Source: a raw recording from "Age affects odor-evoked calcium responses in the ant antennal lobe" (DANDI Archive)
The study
The authors image calcium in the antennal lobe of living clonal raider ants (Ooceraea biroi) about two weeks old (nurse-like) or two months old (forager-like), given five general odorants or two alarm pheromones at 3% or 48%, or paraffin oil solvent, to ask whether odour coding differs with age.

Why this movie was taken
It is one of many recordings in that comparison, not chosen for what it shows. A 60-day-old clonal line B worker received 48% propionic acid, a general odorant, triggered from 2.4 to 7.4 s. The same ant has another propionic acid recording. GCaMP6s (brighter when calcium rises) is in Orco-positive olfactory sensory neurons, whose axons end in the glomeruli. Right antennal lobe; up is lateral, right is anterior (display may be rotated or mirrored). Two-photon, 40 volumes 1.21 s apart, 0 to 47.18 s; 0.385 µm per pixel. Top: mean of 4 planes 25-70 µm deep; bottom: 85-130 µm. Left: fluorescence. Right: dF/F against the first 3 volumes (dark grey none, brighter a rise, black a fall). Only 8 of 33 planes are used, so some glomeruli are missed. Planes were aligned in x and y only; depth shifts can cause flicker or mottling, and bleaching slow dimming.

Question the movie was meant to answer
Does calcium in the sensory axons change around the propionic acid stimulus in this older ant, and if so where, when and for how long?

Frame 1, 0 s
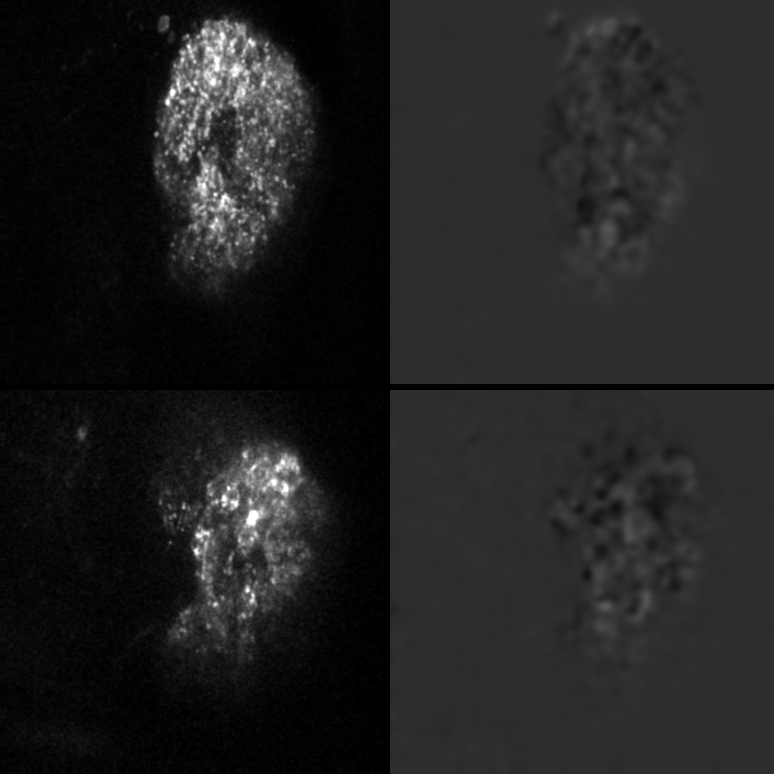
The sensory axons are at rest, about 2.4 s before the odour is triggered. Orco-positive olfactory neurons have their cell bodies in the antenna and send axons to the antennal lobe, where, as known from other work, neurons sharing a receptor converge on the same glomeruli, about 500 in this species. Odour binding opens receptor–Orco cation channels. The resulting spikes travel to the axon terminals, where calcium entry triggers transmitter release onto projection neurons and local interneurons. GCaMP6s reports that terminal calcium but not the activity of those unlabelled partners.

Labelled terminals pack the shallow lobe as dense bright points, while deeper planes show patchier clusters, the brightest near the middle. This resting brightness reflects axon density and GCaMP level as well as calcium, so bright clusters need not be active. The dark centres probably hold unlabelled neurites of other neurons. The dF/F map shows only fine, mixed rises and falls with no glomerulus-sized rise, as expected within the baseline period.

Propionic acid at 48% will test which terminals this older ant recruits. In other insects, acids are often detected by ionotropic receptors that work without Orco, so the response visible here could be sparse even if the ant smells the acid well.

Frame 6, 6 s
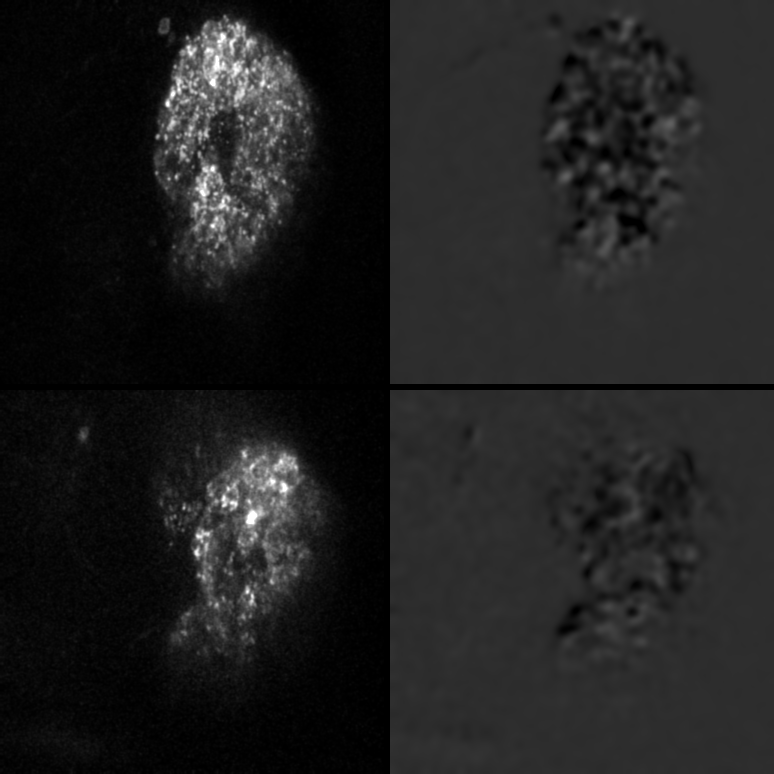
The olfactory axons show no clear odour-evoked calcium rise, although propionic acid has been on for about 3.6 s of its 5 s. The dF/F map is quiet until the trigger, shifts slightly at the lobe's margins by 4 s, then breaks by 5 to 6 s into fine rises mixed with stronger falls at both depths, while the lobe as a whole dims by only about 5%. Neighbouring terminals sharing a glomerulus should brighten together, and here no glomerulus-sized patch does.

The tissue has more likely moved in depth: different bright points enter the shallow planes and the central dark gap looks different, as they would if the planes now cut neighbouring terminals. The ant may have moved in reaction to the acid, but the timing alone cannot show that. Odour can inhibit sensory neurons in other insects, yet such scattered falls, strongest along edges in the deep planes, fit displacement better. A weak response could be hidden, and Orco-independent acid detection remains possible but unseen.

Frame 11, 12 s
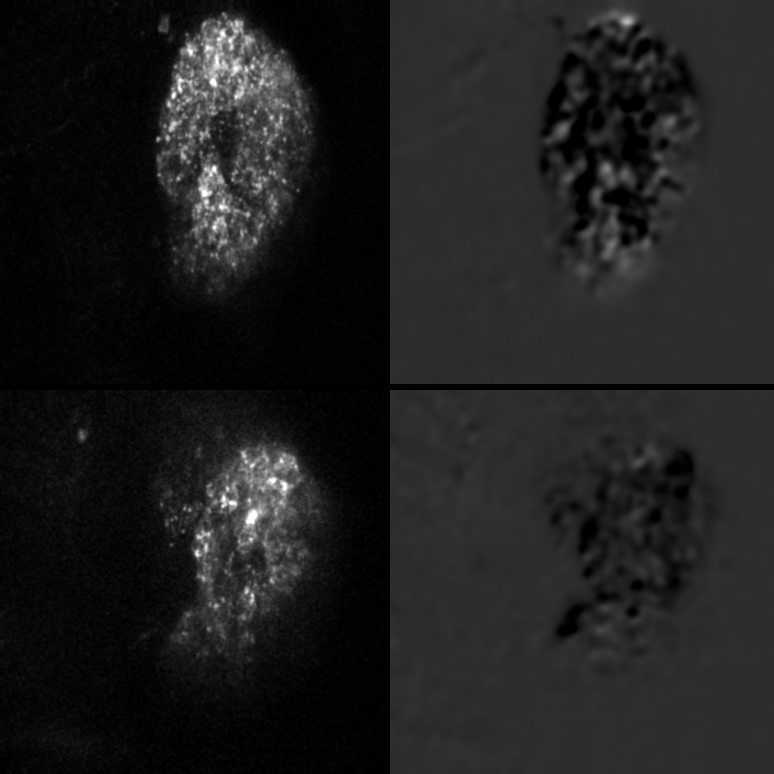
The olfactory axons still show no convincing response to propionic acid, either as the 5 s pulse ends near 7.4 s or in the following 5 s. The shallow terminals return close to their baseline pattern at about 7 s, become mottled at 8 s, nearly recover at 10 s, then turn strongly mottled again at 11 and 12 s. GCaMP6s calcium signals usually decay over a second or more and would not reverse across the whole lobe this way, so the antennal lobe is probably shifting repeatedly in depth, perhaps as the ant moves.

The near-baseline volumes at 7 and 10 s are the most informative: no glomerulus-sized patch stands out inside the shallow lobe, only faint rises along the rims of its narrow and broad ends. The broad-end rim brightens much more at 12 s, just as the mottling peaks, so tissue sliding under the planes probably explains both rims better than calcium entry. Deep falls along the edges last longer and partly deepen. Lasting displacement probably explains them, although inhibition or some bleaching cannot be excluded.

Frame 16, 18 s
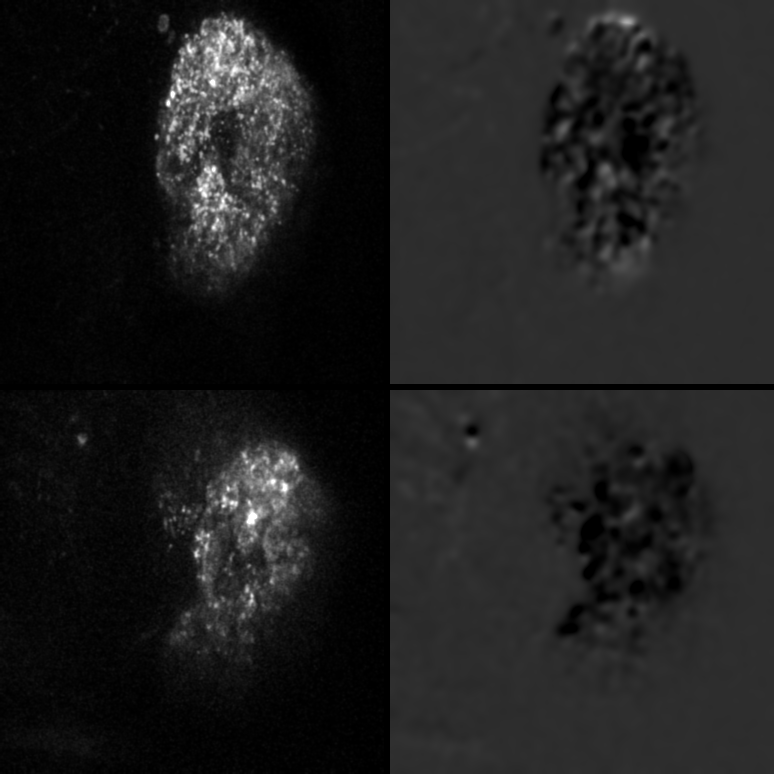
The olfactory axons still show no convincing propionic acid response 5 to 11 s after the pulse, and the lobe sits part-way back towards its starting position without fully returning. Largely the same fine rises and falls recur in the shallow terminals from 12 to 18 s, easing at 13 and 16 s and strengthening at 17 s, so the tissue probably keeps making small movements around this offset.

The small body outside the deep lobe supports displacement: from 13 s it leaves a paired fall and rise because it has moved by about 2 µm relative to the lobe. The shallow central gap, probably unlabelled neurites, also looks wider and darker.

The faint rise at the lobe's narrow end is smooth and persists, so weak, lasting calcium entry there remains possible. However, the opposite end has a brighter rim too, which fits a changed section through the lobe. Deep falls become more widespread, with the deep terminals about 15% dimmer on average; displacement probably contributes, with bleaching or inhibition unresolved.

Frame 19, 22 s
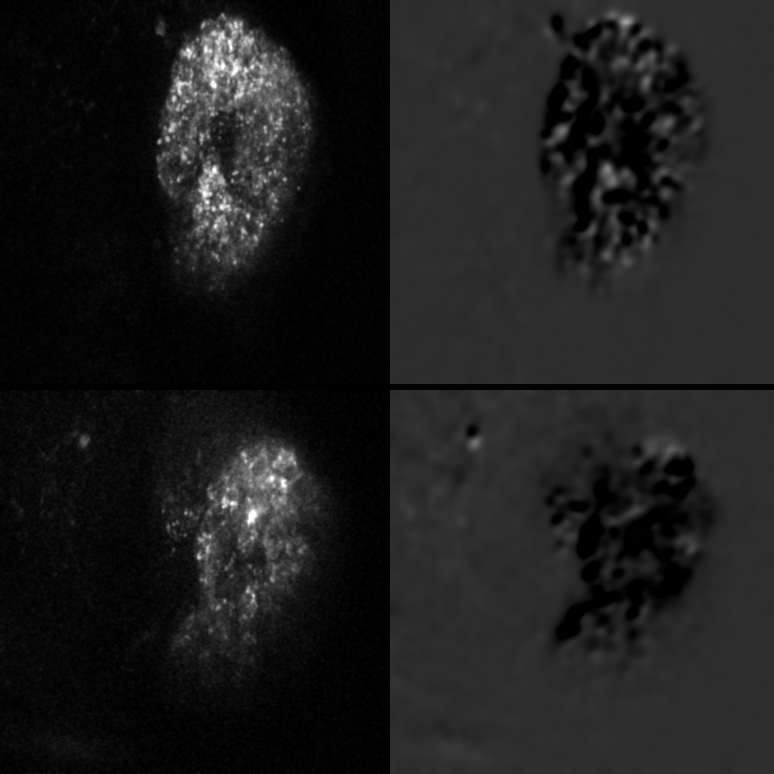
The olfactory axons still show no propionic acid response, and 12 to 15 s after the pulse the lobe moves again. The shallow falls deepen in a single step between 18 and 19 s and then persist to 22 s, while the deep falls keep deepening volume by volume. Bleaching would dim the shallow terminals gradually, and a coordinated late inhibition should follow glomeruli, so a further depth shift is more likely there. The small body beside the shallow lobe supports this by fading and leaving a fall, as if sliding out of the imaged planes.

The deep terminals at the lobe's broad end now show a bright rim directly beside strong falls, a pairing typical of a displaced edge rather than of calcium entry. The smooth rise at the shallow narrow end mostly disappears as the tissue shifts, which weakens the case for lasting activity there. Falls outweigh rises, and the steadier deep decline leaves room for some bleaching or reduced resting calcium.

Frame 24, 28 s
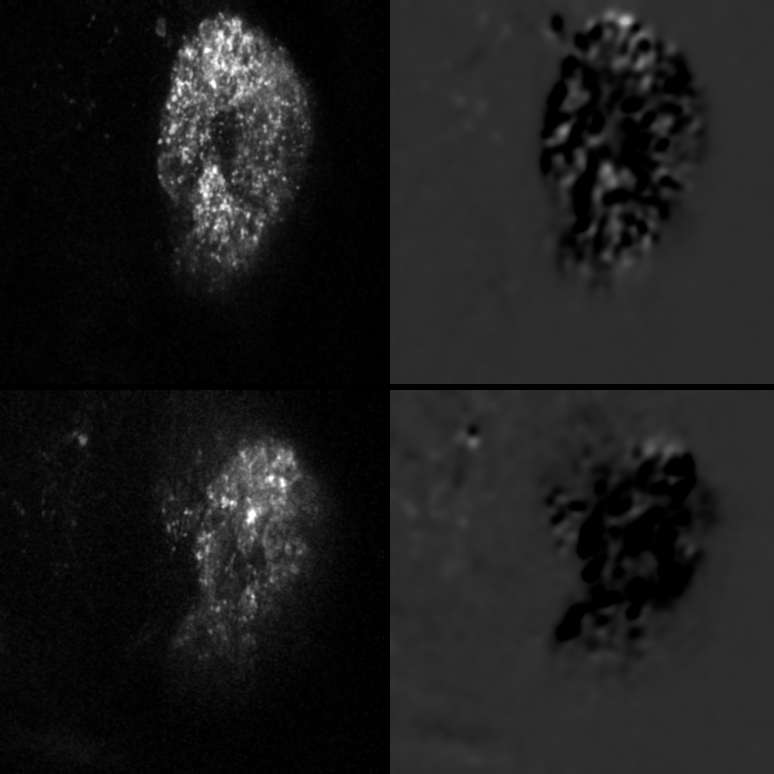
The olfactory axons still show no convincing propionic acid response 15 to 20 s after the pulse, and the lobe mostly keeps the offset it reached at 19 s. The same rises and falls recur in place at both depths, easing at 23 to 24 s and again at 27 s, then returning strongly at 28 s. Bleaching cannot reverse, and terminals across the whole lobe are unlikely to be inhibited and released together within about a second, so small depth movements around the new position probably continue. Bleaching may still add to the deep falls, which remain dominant.

One small, smooth rise persists among the shallow terminals beside the central gap, with a position stable enough to suggest a glomerulus. It borders strong falls and weakens and strengthens with the surrounding mottling, so a different section through densely labelled axons is more likely than calcium entry lasting long after the odour.

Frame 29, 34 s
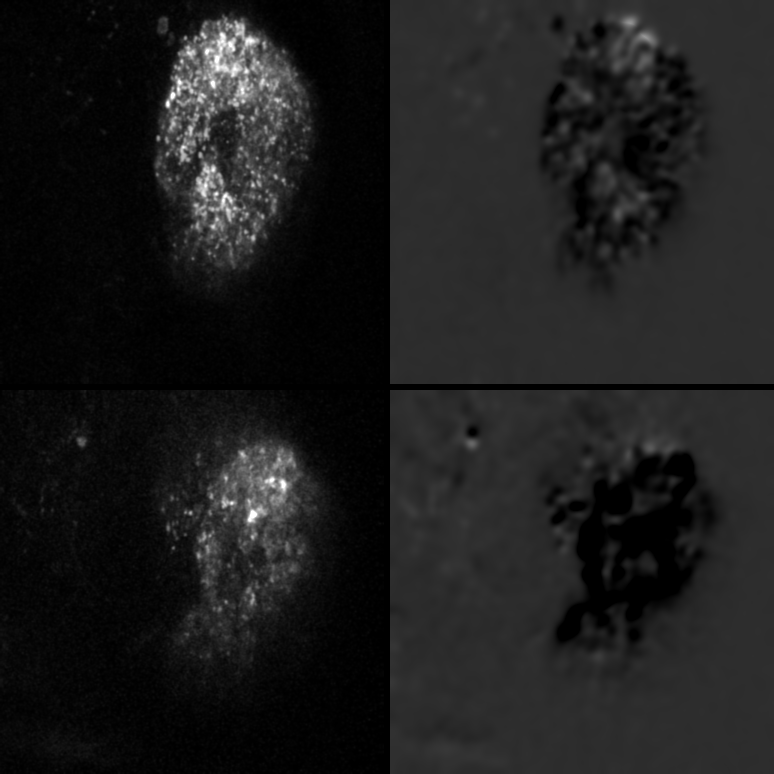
The olfactory axons still show no convincing response to propionic acid 20 to 27 s after the pulse; instead the lobe appears to flip between two positions. Shallow falls are strong at 28, 30 and 33 s but ease at 29, 31 and 34 s, roughly alternating between volumes, and the calmer volumes resemble one another almost exactly. Bleaching or sustained inhibition would not produce that. Body or haemolymph pulsation sampled once per volume could, as could an alternating acquisition offset.

The deep falls ease with the shallow ones at 29 and 31 s but stay strong at 34 s. The tissue may have moved while that volume was being scanned. Even when the deep pattern comes close to its starting layout, its terminals remain about 20% dimmer, so bleaching or lower resting calcium probably adds to displacement.

The rise beside the central gap flips too: it reaches about 30% in the displaced volumes and shrinks to 6 to 9% in the calmer ones, while terminals a little farther from the gap brighten instead. Axons sharing one lasting calcium rise would not trade brightness like this from volume to volume, so a changed section through dense axons explains the rise better than activity.

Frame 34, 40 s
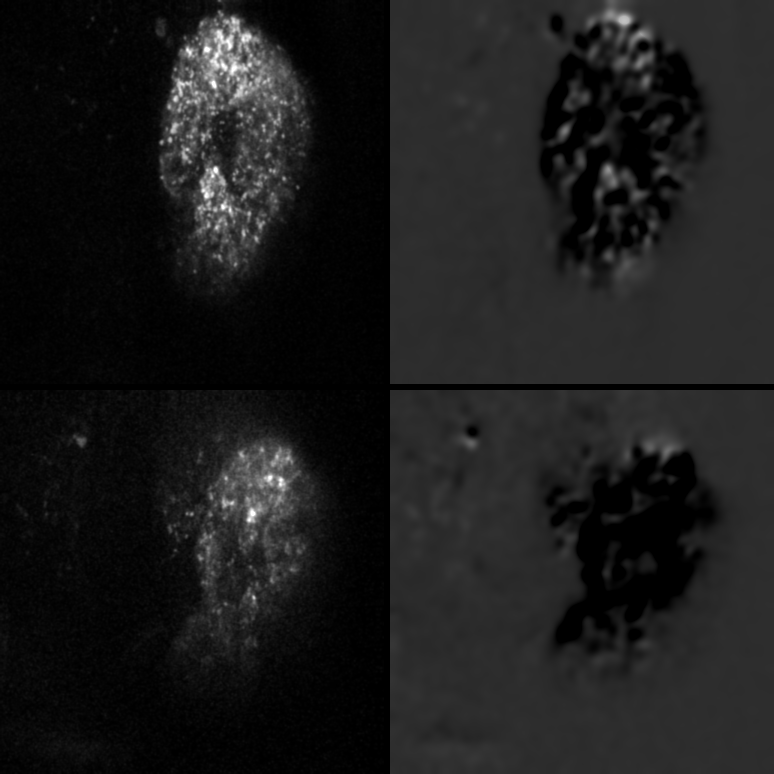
The olfactory axons still show no convincing response to propionic acid 27 to 33 s after the pulse, and the lobe appears to spend longer at its displaced depth. The shallow falls strengthen at 35 s, ease at 36 s, then stay strong from 38 to 40 s. This breaks the earlier near-alternation, so irregular body movement or slow drift now seems likelier than a fixed alternating acquisition offset.

The deep falls also loosen at 36 s and spread again by 38 to 40 s, so the two depths move together for most of this interval. Deep falls never clear, however, and the deep terminals reach about 35% below their starting brightness at 40 s, leaving room for bleaching or lower resting calcium as well as displacement.

The smooth rise at the shallow narrow end, absent at 34 s, returns at 35 s and weakens somewhat at 36 s. The rise beside the central gap nearly vanishes at 36 s and returns to about 20 to 30% in the displaced volumes on either side. Both follow the tissue's position, which weakens the case for lasting calcium entry in either place.

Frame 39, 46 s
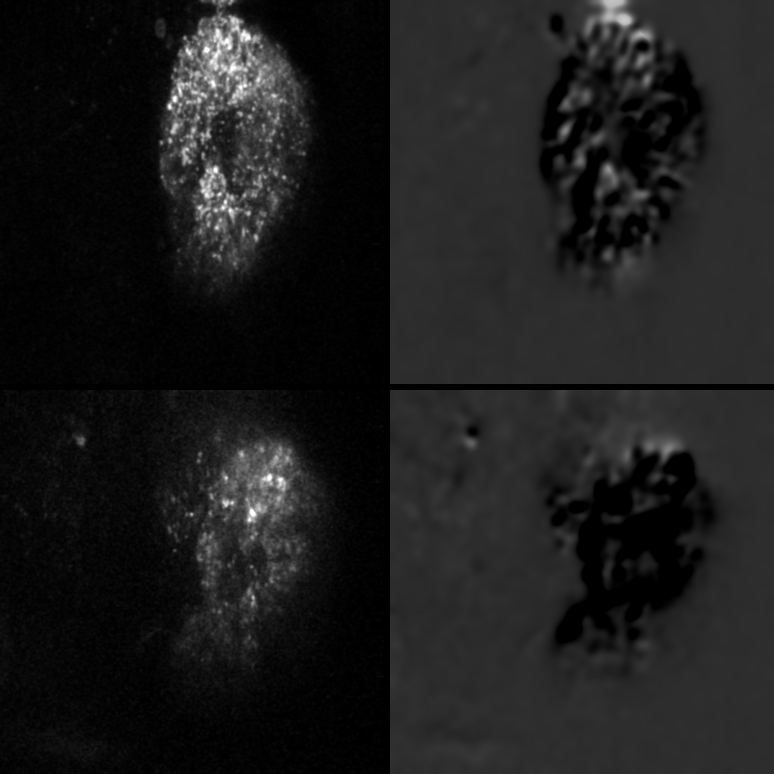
The olfactory axons end the recording without a convincing propionic acid response, 33 to 39 s after the pulse. Inside the lobe, the mottling eases slightly at 41 to 42 s, then holds nearly the same pattern to 46 s, so the tissue is probably resting close to its displaced depth.

The new change lies just outside the lobe's broad end, where a bright, beaded structure appears at 44 s, peaks at 45 s and is slightly dimmer by 46 s. It reaches the edge of the imaged field and joins the lobe by a thin beaded neck, so it is probably labelled axons sliding into view. Calcium entry is less likely so late, and the lobe's own broad-end rim has already brightened whenever the tissue was displaced.

Beside the central gap, the small rise holds at about 30% while the lobe stays displaced, as a changed section would. The terminals under it look partly ring-like, which could be one glomerulus cut through an axon-rich rim, but this is a guess. Weak or Orco-independent responses remain untested here, so the ant may still smell the acid.

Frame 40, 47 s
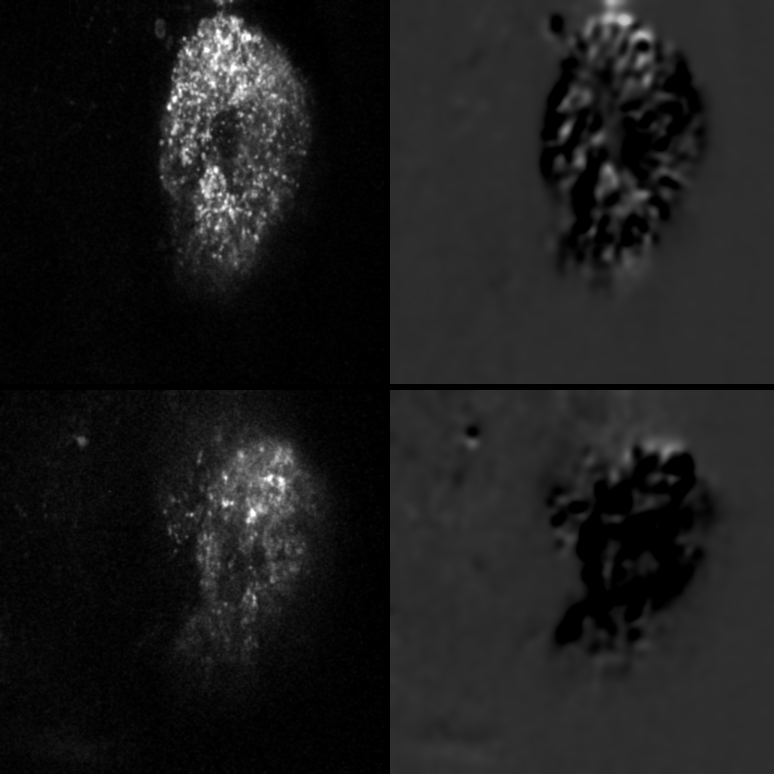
The olfactory axons change little in this last volume, about 40 s after the pulse, so the lobe is still probably resting near its displaced depth. Nearly the same rises and falls persist among the terminals at both depths.

The bright structure just outside the broad end is already dimmer than at 46 s, with no matching change inside the lobe. A structure sliding partly out of the imaged planes or field explains this most simply, although one volume cannot exclude a brief local signal. The terminals beside the central gap look less ring-like now while their rise stays about the same, so the ring is not firm evidence of a glomerular rim.

Overall, this recording shows no calcium rise in the Orco-positive axons that can be tied to propionic acid. Displacement could have hidden a weak response. The deep terminals end about 30% dimmer than they began and the shallow ones about 12%, and bleaching may be part of that, so this is not proof that the axons stayed silent.

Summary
Orco-positive olfactory neurons detect odours in the antenna and send axons to antennal lobe glomeruli. GCaMP6s reports calcium in their terminals, where its entry triggers transmitter release onto unlabelled partners. Resting terminals at 0 s were densely packed in the shallow lobe and patchier deeper, with only fine dF/F fluctuations. During the acid pulse (2.4 to 7.4 s), mottled rises and falls appeared by 5 to 6 s, but no glomerulus-sized rise stood out. The shallow pattern nearly recovered at 7 and 10 s, then broke up again by 12 s. A further shallow step came at 18 to 19 s, followed by partial reversals until about 36 s and a steadier displaced state to 47 s. These changes mostly cross the lobe without following glomeruli, and small structures beside it shift or fade, so the tissue probably moved in depth. The deep terminals ended about 30% dimmer and the shallow ones about 12%, perhaps partly through bleaching or lower resting calcium.

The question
The movie answers only partly. I saw no calcium rise in the sensory axons that could be tied to propionic acid, so I can assign no responding glomerulus, onset or duration. The volumes at 7 and 10 s are the best evidence, because the shallow lobe was near its baseline position and only its end rims brightened faintly. The frames at 12, 28, 40 and 47 s show widespread falls with scattered rises, better explained by displacement. The preparation can report odour: in another recording of this ant, 3-hexanone drove several deep glomeruli during the pulse. In its other propionic acid recording, one deep glomerulus roughly doubled in brightness from about 9 to 10 s and stayed raised. The approximately matching spot here did not rise, but it was already bright before the odour, so a raised starting level could hide a response. A strong, broad response is therefore unlikely, but a weak or brief one, or inhibition, could be hidden. Most planes were not viewed, and one trial cannot show an effect of age.

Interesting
1. The lobe apparently began moving during the acid pulse, by 5 to 6 s, without a clear Orco-axon response. The ant might sense the acid through Orco-independent receptors, as mosquitoes do for some acids through Ir8a (PMC12193925), or react to airflow, or move spontaneously. This ant's other acid recording had much weaker mottling during the pulse, and its 3-hexanone recording became strongly mottled, so acid-specific movement is not supported. Confidence is low. Filming the body during repeated acid, solvent and no-odour trials would help. Orco mutants would be hard to interpret, because this ant loses glomeruli without Orco (PMC11160473).

2. The deep terminals kept dimming through 28 and 40 s, while shallow changes partly reversed. Even at 29 to 36 s, in volumes where their pattern lay close to its starting layout, they were about 20% dimmer, so displacement alone is an incomplete explanation. Bleaching or falling resting calcium could add to it. In another ant given propionic acid, rounded, glomerulus-sized falls developed during and after the pulse, so odour-linked inhibition deserves a test. A calcium-insensitive red marker in the same axons, with unstimulated recordings, would help.

3. A small rise beside the shallow central gap grew to about 30% whenever the lobe was displaced and shrank to under 10% at 29, 31, 34 and 36 s, when it eased back. A changed section through dense axons, perhaps one glomerulus entering the planes, is therefore more likely than lasting calcium entry. Confidence is moderate. Three-dimensional registration of all 33 planes would test this.

